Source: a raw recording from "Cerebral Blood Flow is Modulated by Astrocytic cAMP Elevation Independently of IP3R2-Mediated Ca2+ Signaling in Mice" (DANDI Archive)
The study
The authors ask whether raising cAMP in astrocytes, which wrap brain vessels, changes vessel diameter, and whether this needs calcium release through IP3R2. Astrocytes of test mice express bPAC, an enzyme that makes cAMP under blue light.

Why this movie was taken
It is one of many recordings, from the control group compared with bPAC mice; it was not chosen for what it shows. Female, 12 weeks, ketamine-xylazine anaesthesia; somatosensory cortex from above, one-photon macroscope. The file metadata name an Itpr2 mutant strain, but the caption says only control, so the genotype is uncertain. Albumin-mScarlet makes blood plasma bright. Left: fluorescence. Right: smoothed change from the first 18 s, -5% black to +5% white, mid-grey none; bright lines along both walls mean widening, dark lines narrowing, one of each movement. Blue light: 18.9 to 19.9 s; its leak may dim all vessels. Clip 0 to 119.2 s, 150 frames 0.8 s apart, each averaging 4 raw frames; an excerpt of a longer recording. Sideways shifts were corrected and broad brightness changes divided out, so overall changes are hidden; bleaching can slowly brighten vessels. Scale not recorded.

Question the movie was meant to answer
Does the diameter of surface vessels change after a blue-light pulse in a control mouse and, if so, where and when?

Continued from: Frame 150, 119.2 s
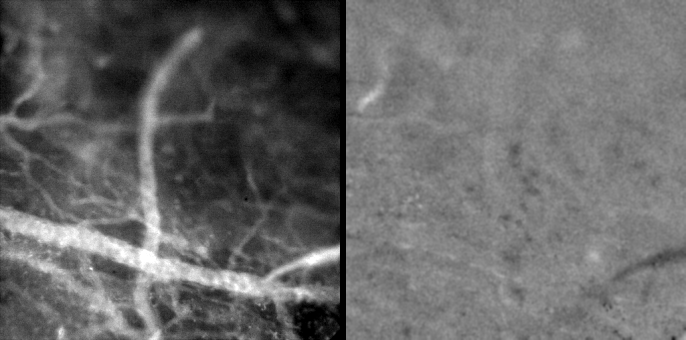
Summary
Labelled albumin fills the plasma, so each vessel's signal depends on lumen width and on how many red cells displace plasma. Smooth muscle could change the first; uneven flow changes the second. The thin vessels already carried moving slugs before the light (4.8–8.8 s), and a weak many-vessel event passed at 11.2 s. At 19.2 s all vessels dimmed across the lumen and recovered by 20.0 s, probably light leak. Thin vessels then gained signal in brief bursts around 23, 30, 42, 58 and 69 s, with weaker ones at 75, 97 and 107 s, most clearing within 1–2 s. In the strong bursts the middle of the cross-running branch turned low while its neighbours brightened. In the cross-running branch and the oblique vessels the slugs moved toward the shared base, so the thin tree is probably venous; a vessel beyond the long vessel carried blood the opposite way. Sharpness hardly changed during bursts, so passing plasma-rich and red-cell-rich blood explains them better than depth movement or muscle relaxing and recovering. The curved branch changed more slowly. The side vessel faded at a nearly constant rate from before the pulse to the end.

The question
The movie answers mostly no: no surface vessel shows a resolved diameter response to the blue pulse. In the first 8 s after it, trunk and long-vessel widths stayed within about 1% of baseline, close to their spread before the light. The trunk's profile then broadened slowly, by about 1–2.6% near 85 s, with most of the rise after 60 s. Its two sides gained unequally and thin vessels lie alongside, so a real widening is unproven and is a poor match for a 1 s pulse. Thin vessels did change from about 2–4 s after light onset, but their lumens are too narrow here to separate width from plasma content, and similar, weaker events came before the light. Another recording of the same mouse and field shows the same burst pattern strongly at 2.4–4.0 s, before its pulse, so it can arise spontaneously. That recording also has a burst near 20–21 s, so light as an occasional trigger cannot be excluded. Light alone can dilate arterioles without an opsin [PMC5290324], but nothing here requires it. Control recordings with single pulses cannot show what astrocyte cAMP or IP3R2 does.

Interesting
1. The middle of the cross-running branch almost disappears from the fluorescence at 43.2 and 68.8 s and is back within about 2 s, while other vessels brighten. In the second recording, where these vessels are in focus, the same branch darkens as its neighbours brighten. I am sure of the fading and fairly sure that focus is not the cause; packed red cells fit best, brief collapse is possible. Line scans with labelled red cells and a breathing record would separate these and could show what times the bursts.

2. The curved branch has repeated slow high phases, including before the light and near 99 and 111–114 s. This may be spontaneous vasomotion or varying red-cell content; confidence is moderate for recurrence, low for mechanism. Longer recordings without light, with labelled smooth muscle and red cells, would test it.

3. The hook-shaped upper vessel switches between two levels: high at 28.8–37.6, 41.6–44.8 and 82.4–83.2 s, near baseline between. It filled from its bend and, at 45.6 s, emptied from there too. Plasma flowing without red cells would do this, perhaps when red cells are diverted at an upstream branch. I am sure of the switching, moderately sure of the cause. Imaging the upstream branch point with labelled red cells would test it.

